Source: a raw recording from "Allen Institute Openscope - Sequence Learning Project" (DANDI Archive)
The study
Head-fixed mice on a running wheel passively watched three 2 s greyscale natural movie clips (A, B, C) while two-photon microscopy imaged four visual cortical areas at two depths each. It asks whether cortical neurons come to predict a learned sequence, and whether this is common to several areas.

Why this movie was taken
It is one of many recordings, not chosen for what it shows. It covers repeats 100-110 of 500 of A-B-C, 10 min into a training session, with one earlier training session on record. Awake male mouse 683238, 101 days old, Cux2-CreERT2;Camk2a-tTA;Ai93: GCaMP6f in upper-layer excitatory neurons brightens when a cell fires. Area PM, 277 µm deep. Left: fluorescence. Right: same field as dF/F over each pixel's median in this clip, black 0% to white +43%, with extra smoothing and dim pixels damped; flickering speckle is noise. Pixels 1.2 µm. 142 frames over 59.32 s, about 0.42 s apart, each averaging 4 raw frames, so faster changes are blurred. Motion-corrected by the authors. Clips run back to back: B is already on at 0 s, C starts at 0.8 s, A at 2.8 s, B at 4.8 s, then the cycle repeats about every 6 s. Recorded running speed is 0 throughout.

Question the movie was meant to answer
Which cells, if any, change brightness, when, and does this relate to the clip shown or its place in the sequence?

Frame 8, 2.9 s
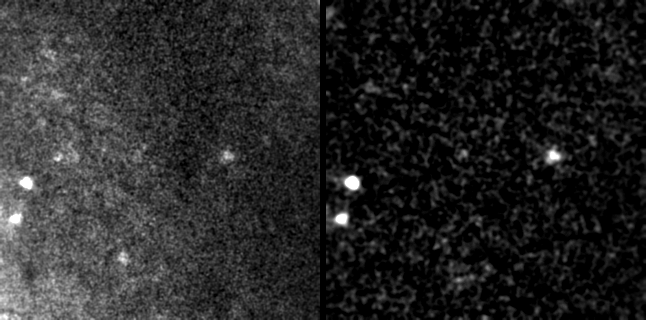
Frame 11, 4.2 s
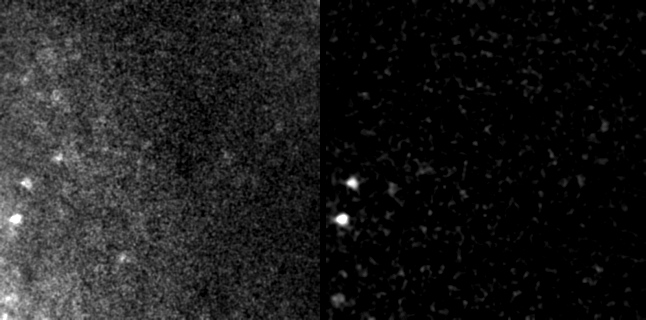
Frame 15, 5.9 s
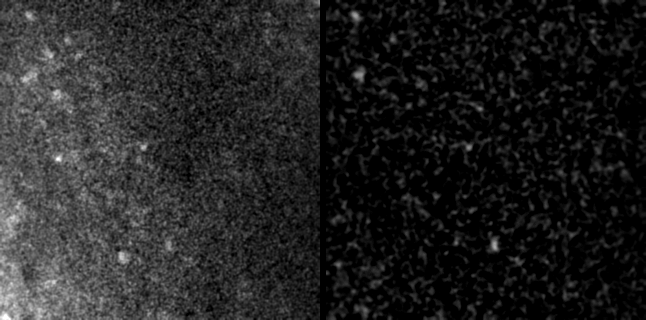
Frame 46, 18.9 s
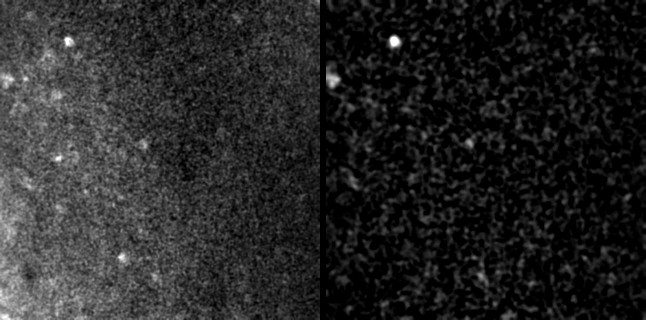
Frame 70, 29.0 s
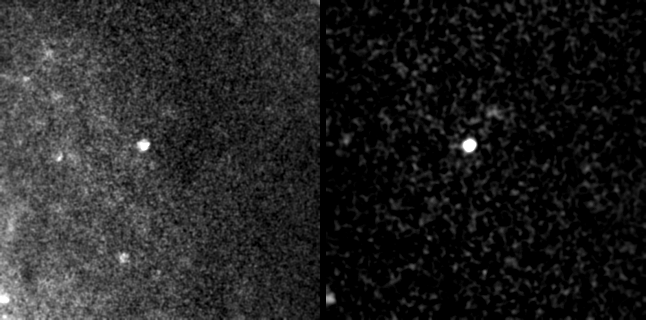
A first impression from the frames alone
Late-A firing, 1.3 to 1.7 s into A, in a cell whose response may depend on fixed order. Frames: very bright at 4.2 and 10.1 s, weak near 16.4, 22.3 and 34.5 s, all late in A, besides activity elsewhere such as 2.9 s. Per the notes, it repeats on seven consecutive cycles the day before and gives no clear response to most A clips in random order the day after. Inference: late A is where anticipation of B would appear, but late-A image content explains the timing equally well. If A content alone drove it, random order should preserve it, unless the cell drifted, dimmed or adapted.

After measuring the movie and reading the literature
Late-in-clip firing that vanished in random order
One neuron in a mouse's visual cortex fired about a second and a half into clip A on 7 of 10 and about 5 of 10 showings on two days of fixed-order viewing, but on none of 10 the next day with clips in random order, when it fired mainly around blank grey screens; whether the order or ordinary day-to-day change caused this cannot be told.

Untested first. The claim needs this cell's A response just before and just after a switch to random order on the same day, or B omitted after A; neither is in these clips. Order and date are completely confounded, in one cell of one mouse.

What is seen. A neuron at the left edge of this PM field fires late in clip A. In the main movie it does so strongly twice and weakly three times in ten A clips, then stops. Locking to the cycle exceeds a shuffle (p 0.006), but only two to four events pass a strict threshold. The first strong one is not clean, since the cell was already active before A began. The day before, it answered seven of ten A clips, consecutively, peaking 1.3-1.8 s after onset. The day after, in random order, it answered none of ten, whatever the ROI or surround correction. Fields register well, and drift is negligible. The observation therefore holds.

The cell was not dead that day: it fired strongly around grey screens, in two large episodes noticed after the fact (circular-shift p 0.007). Three other cells, nearly silent to A in the fixed-order clips (1, 0 and 1 of 20), now answered 7, 5 and 5 of ten A clips, one of them late in A. Neither of the finder's refuters is met.

What is inferred. Order dependence remains possible but is not the best-supported reading. Fixed order did not guarantee the response, as about eight of twenty predictable A clips gave none, in runs. When chance put A after C in the random block, the response did not return, though only twice. Against my own reading, within-session gating alone would give ten misses in a row only about 1-2.5% of the time, so something changed between the days, and the firing around grey is not what a plain gain loss predicts. Movie-response peaks in mouse V1 are known to appear and vanish between sessions and to keep their timing while gain changes. I favour late-A image drive with state-dependent gain and day-to-day turnover (about 60%) over learned-order dependence (25%), adaptation (10%) and mistaken identity (5%). Anticipation of B cannot be told from late-A content.

In two other mice, clip-locked cells spread over the whole cycle, so a cell peaking late in A needs no special account. Frame averaging cannot create the locking, but three one-minute excerpts could exaggerate a difference between days.

No source paper was found. The nearest opened paper is PMC8397766; what this adds is one example in PM over one day, coinciding with a change of order.

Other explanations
1. The response depends on learned order or longer context (anticipation of B, or place in A-B-C). About 25%; inferred.
FOR: present in both fixed sessions (about 12/20), 0/10 in random order, cell still active; neither of the finder's refuters was met; reverse changes in three other cells.
AGAINST: about 8/20 fixed-order misses; 0/2 when C preceded A; day and order fully confounded. Nothing here separates anticipation of B from late-A content. The decisive test (same cell across the within-session switch, or B omitted) cannot be run on these clips.

2. Short-term adaptation or stimulus history in the random block (10 A clips in about 48 s, some back to back). About 10%.
AGAINST: the A clips at 0.8 s, and at 46.9 s (10 s after the previous A ended), also gave nothing. Earlier trials are unseen.

3. Different cell, small focal shift or overlapping neighbour. About 5%.
FOR: mean image slightly different at the ROI, blob 1-2 px off.
AGAINST: strong registration, 0/10 also with the ROI moved 1.5 px, neighbour uncorrelated.

4. Noise or display artefact: <1% for the strong events (9 of 20 fixed-order clips); real possibility for any single weak one.

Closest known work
NEAREST: PMC8397766 (opened, passages): V1 responses to repeated natural movies drift across sessions, with independent emergence and disappearance of single-cell response peaks, sometimes sudden. Same: loss and gain of clip-locked peaks between sessions. Differs: V1, weeks, no change of clip order; stability in higher visual areas left open. What is left as new: a single PM example over one day in which a lost late-clip response coincides with random order and firing around grey.

PMC8397750 (opened, passages): movie responses are precisely timed episodes with unstable gain. Differs: V1, weeks, one movie.

PMC10849505 (opened, passages): ABCD gratings, V1 L2/3; elevated activity at an omitted element, little evidence of order errors, timed activity in grey intervals, some ramping already at baseline. Differs: 250 ms gratings, no random-order clips.

PMC12803279 (opened, passages): V1 responses depend on global sequence context relative to random controls. Differs: oddball gratings, V1.

PMC9481246 (title and abstract only): behavioural state contributes to apparent drift in movie responses.

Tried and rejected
- Cell silent or lost on the later day: rejected, it fires at 27-31 and 42-43 s.
- Misregistration, drift, repeated frames: not found.
- ROI size, position or surround subtraction making the absence: rejected, 0/10 in 12 variants.
- Contamination from the active neighbour: r 0.04.
- Within-session on/off gating alone: about 1-2.5%, so insufficient.
- A clip not driving the field in random order: rejected.
- Simple C-before-A rule: 0 of 2, too few to exclude.
- Random order abolishing clip tuning in general: in another mouse (LM, rec_16015066) 30 of 51 ROIs were clip- or grey-selective, several on 6-8 of 10 showings of one clip.
- Late A as a special phase: in two other mice, 1 of 16 and 2 of 12 cycle-locked ROIs peaked 1.6 s into A, the rest spread over the cycle.
- Grey firing as an omission response: no consistent predecessor; grey at 48.9 s after A gave nothing.

AVERAGING AND EXCERPTING: each frame averages 4 raw frames, which blurs onset by about 0.4 s but cannot create clip locking or remove 0.3-0.5 transients from ten trials. The median baseline is per clip, so slow changes of resting brightness between days are hidden. The choice of three one-minute excerpts could well produce the day difference, given responses that come and go within a minute.

